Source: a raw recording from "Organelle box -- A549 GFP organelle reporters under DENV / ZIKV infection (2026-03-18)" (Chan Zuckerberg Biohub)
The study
Live A549 human lung adenocarcinoma cells, each well carrying one GFP-tagged organelle marker, are imaged in 3D every 6 h under dengue infection, Zika infection or no infection (two control wells).

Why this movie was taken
It is one of 8 dengue fields (well C2) with this marker, collected for comparison with 9 Zika and 16 uninfected fields; it was not chosen for what it shows. Left panel: GFP-tagged TOMM70, marking the mitochondrial outer membrane, as a maximum projection that may not span the whole cell depth (gamma 0.7; the brightest parts can saturate). Right panel: label-free phase of the same field, one plane, reconstructed from brightfield. Spinning-disk confocal, 0.353 µm per pixel. Four frames only, at 0, 6, 12 and 18 h after the first; filming began a few hours after virus was added, dose not given. No channel reports which cells are infected. Cells can move, divide or detach unseen between frames. Contrast is fixed; bleaching, drift and focus are uncorrected. Fields of one well may overlap and are not independent replicates.

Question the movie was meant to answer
Do mitochondrial distribution and shape, or cell number and form, change over 18 h in a dengue-exposed well, and does any change differ from the uninfected wells?

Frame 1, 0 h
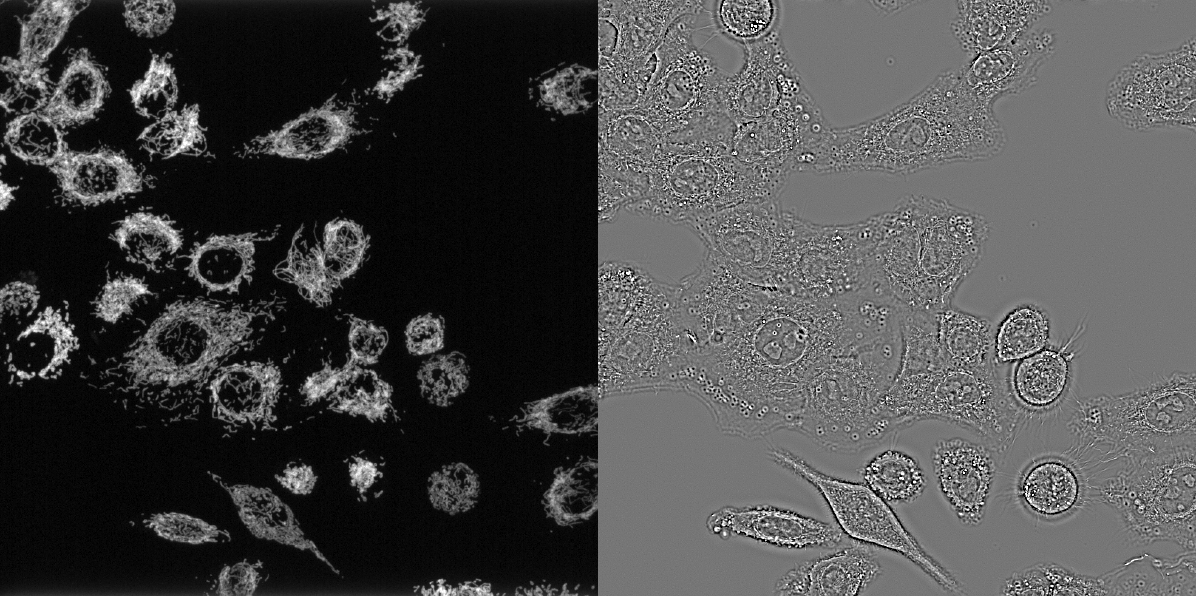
These A549 lung epithelial cells carry their mitochondria as dynamic networks, reshaped by fusion and fission and moved along microtubules. GFP-TOMM70 outlines them because TOMM70 is an outer-membrane receptor for protein import; in other work it also helps relay antiviral signals from MAVS. Dengue replicates on ER membranes, which touch mitochondria, and other studies report both virus-driven elongation (through reduced DRP1 activity) and fragmentation (through mitofusin cleavage). The experiment asks whether either appears here, and whether cells are lost.

A few hours after virus addition, most cells look well attached, spread in flat patches with clear nuclei and nucleoli. Their mitochondria form dense tubules around the nucleus, thinning toward the edges, with some strands crossing above or below it. Cells already differ: one has long, looping filaments, the large flat cell has many short tubules, and a neighbour has thick, blunt fragments. Several cells are round, and those with retraction fibres and mitochondria scattered throughout are probably in mitosis, though poor attachment or early death could also round a cell. Dengue usually needs about a day to complete a round of replication, so this variety is probably mostly pre-existing; without an infection marker, no single shape can be assigned to virus.

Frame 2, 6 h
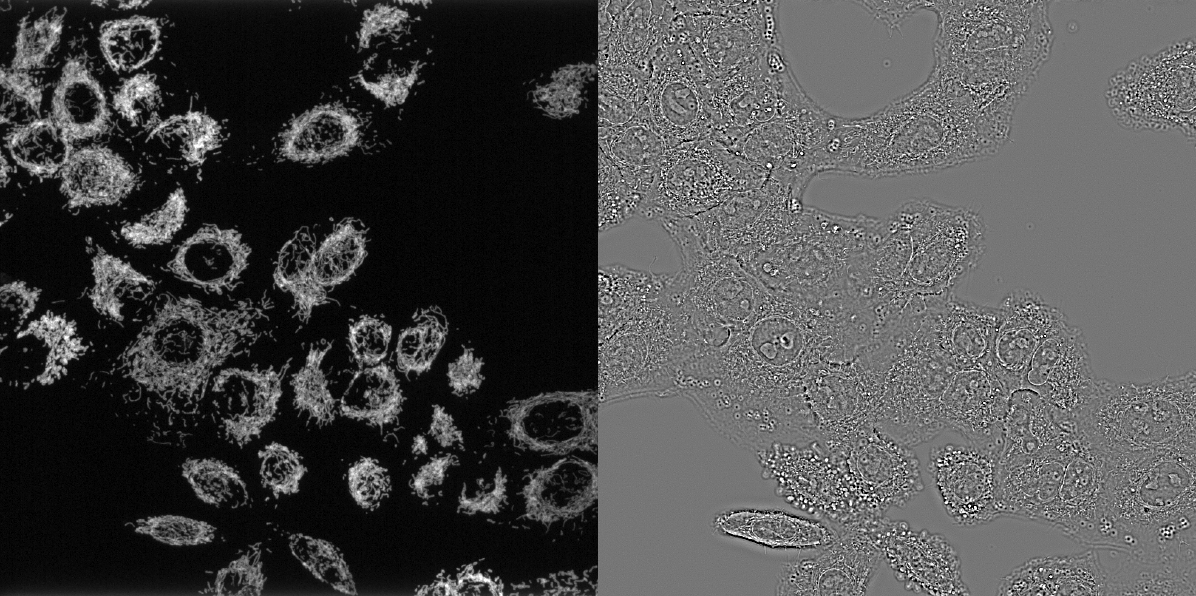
The culture is still growing and spreading, with no dying cell in view. Where the round cells with retraction fibres stood, flat cells with clear nuclei now sit in small groups, more numerous than before. This supports the mitosis reading, with daughters respreading, although division fell between frames and migration could add cells. The spindle-shaped cell is no longer there. Two cells covered in refractile blebs or vesicles now lie about 20 µm to either side along its old long axis, possibly its daughters, or the contracted cell and a migrant. The bead-covered round cell beside it has flattened, so late attachment remains possible there.

Mitochondria have rearranged more than they have changed form. The large flat cell keeps its short tubules, and the paired cells keep long filaments. The blunt fragments also persist in their cell. In one spread cell, the trailing strand of mitochondria has largely withdrawn into a ring around the nucleus while its cytoplasm stays extended, suggesting transport along microtubules rather than cell shrinkage. Others hold one-sided crescents, as some did before. No shift toward elongation or fragmentation is shared across cells, so nothing here yet points to dengue.

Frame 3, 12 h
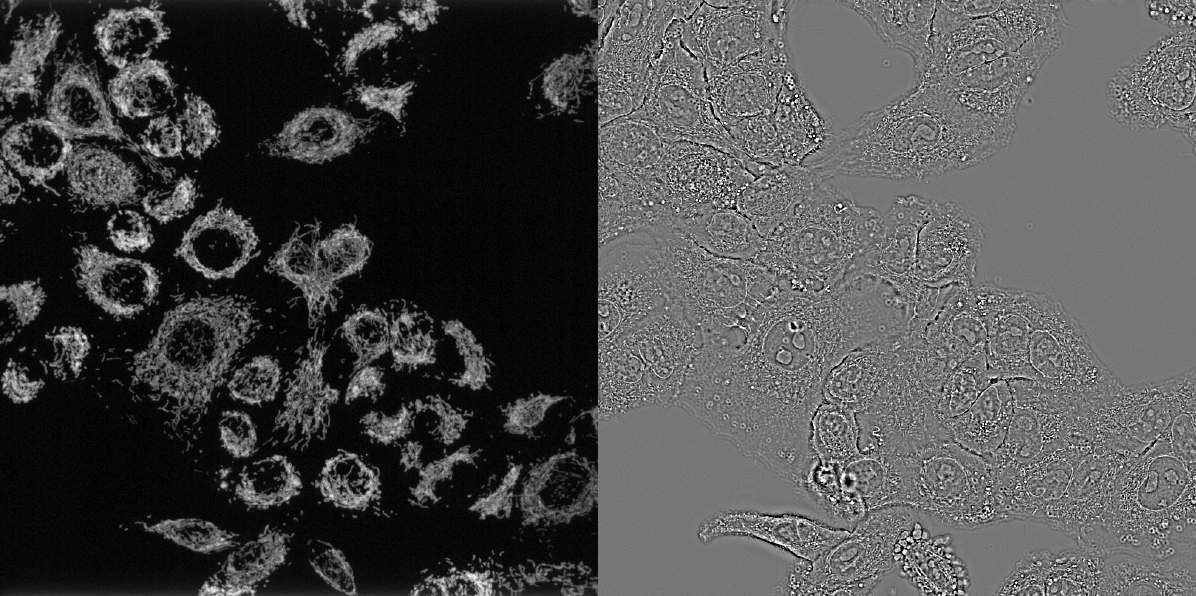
The population is probably still proliferating, with division the simplest explanation for most changes. Beside the large flat cell, two compact cells with rounded mitochondrial networks occupy the place of one larger cell, as daughters would. The cell with blunt fragments has likewise given way to two smaller cells with adjoining nuclei. Their mitochondria are only slightly thinner, with some threads among stubby pieces. If these are its daughters, that shape was at most partly relaxed by division; in other cells, mitochondria fragment for mitosis and refuse afterwards. Migration could also explain either pair.

Neighbours crowd together with sharper borders, while the elongated cell below them extends a curved process. One cell's lopsided mitochondrial mass now forms a ring around its nucleus, the opposite of progressive collapse. The large cell keeps short tubules and the paired cells keep long filaments, so no common shape change has emerged. One of the two bead-covered cells is no longer recognisable. Close to its place is a cluster of refractile round bodies with only a few bright mitochondrial fragments, so that cell probably died, though it could have moved among the compact cells. The other remains attached with larger surface blebs and an intact mitochondrial network. One probable death cannot be tied to dengue.

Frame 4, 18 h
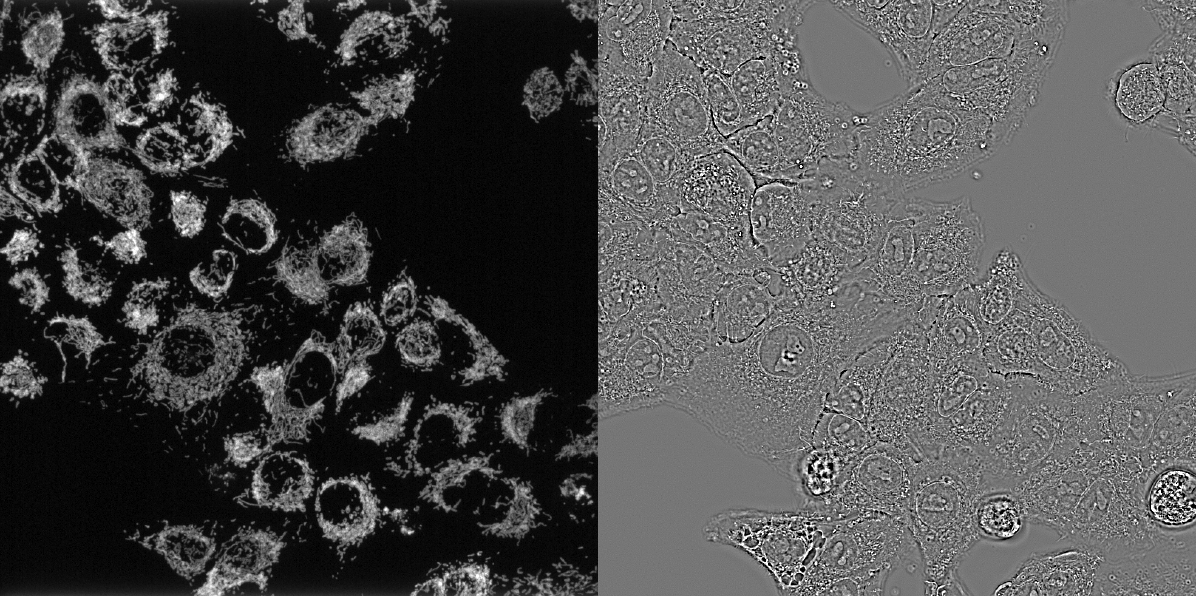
The layer keeps filling by probable division, but cell stress and loss are now clear too. Several cells with wide perinuclear mitochondrial rings, including the one above the large flat cell, have given way to two smaller cells with partial rings, as daughters would. Their mitochondria remain tubular.

The elongated cell has filled with large vacuoles, probably swollen endosomes, macropinosomes or ER, while staying attached with a mitochondrial network. Vacuolation occurs in some flavivirus infections; Zika can swell the ER into vacuoles (PMC6971992), but general stress can do the same. The refractile cluster has become one granular round body. Two more have appeared well away from it, both with only TOMM70 fragments or clumps. The larger, about 20 µm across, sits where a big spread cell had a clear nucleus and a full mitochondrial ring 6 h earlier, so that cell probably rounded up and died. Cells rounded earlier with retraction fibres kept mitochondria throughout, which argues against ordinary mitosis, though some could lie outside the projection. The remaining bead-covered cell is gone from its place by death, detachment or migration. Another round cell, with dense mitochondria, may be in mitosis.

The large cell retains short tubules, while the paired cells' filaments have drawn into denser masses. With no shared elongation or fragmentation, only comparison with uninfected wells could attribute these changes to dengue.

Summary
A549 cells position their mitochondria along microtubules and reshape them by fusion and fission; GFP-TOMM70 shows the outer membranes. At 0 h, most cells were spread with perinuclear tubules, but one had thick, blunt fragments and others had long filaments. Several cells were round with retraction fibres. By 6 h, groups of flat cells with clear nuclei occupied their places, most simply explained by mitotic exit, and two bead-covered cells flanked the former site of a spindle-shaped cell. Pairs of smaller cells then replaced larger ones at 12 and 18 h, and cells covered about 64% of the field at first and 77% at the end, so probable division and spreading outpaced loss. Mitochondria moved between rings, crescents and extended strands in individual cells, while the large flat cell kept many short tubules throughout. One bead-covered cell gave way to a refractile cluster by 12 h. By 18 h there were three granular bodies, one in place of a large spread cell, and one heavily vacuolated cell. Most neighbours stayed attached with largely tubular mitochondria.

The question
Mitochondrial distribution changed within cells from 0 to 18 h, but cells showed no common shift to elongation, fragmentation or perinuclear collapse. Average tubule width and segment length overlapped at 18 h with three uninfected fields from two wells. Visible cell number rose, though migration could contribute. Cell-covered area grew 1.2- to 1.3-fold in this and two other dengue fields, and 1.3-fold in the uninfected fields, a small difference from one dengue well. Cell loss differed more: all three dengue fields contained refractile, probably dying cells, in one of them already at 0 h, and two had a heavily vacuolated cell at 18 h. No comparable collapsed or honeycombed cell was recognised in the three uninfected fields, although bead-covered cells occurred there too. This suggests more stress in the dengue well, but one well, few events and no infection marker cannot make virus the cause. About one replication round may also be too short for strong mitochondrial effects; mitofusin cleavage by dengue protease has been shown in A549 cells (PMC4696832), but in only part of the protein pool. Six-hour gaps hide rapid fission and fusion, and cell identities are uncertain.

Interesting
First, an elongated cell became filled with large vacuoles between 12 and 18 h yet stayed attached and kept a mitochondrial network, and a second dengue field held a similar cell. This could be macropinocytosis, endosome swelling or ER dilation, as Zika causes (PMC6971992), from virus or other stress. The vacuolation is clear, its cause unknown. Dextran uptake, LAMP1 and ER markers, with NS3 or dsRNA staining, would separate these.

Second, the large flat cell showed no division while its neighbours multiplied. Its nucleus stayed about 18 µm across, with large nucleoli already present at 0 h that changed outline between frames. It may be polyploid or senescent; low to moderate confidence, as one plane can mislead about nucleoli. DNA content, EdU, p21 and fibrillarin would test this.

Third, large spread cells can be lost within one 6 h interval: the cell replaced by a granular body at 18 h had a clear nucleus and tubular mitochondria at 12 h. If it died, collapse was rapid, without mitochondrial fragmentation visible at the previous time point; moderate confidence, because the collapse itself was not filmed. Imaging every few minutes with a membrane-potential dye, caspase reporter and viral antigen staining would give the order of events.

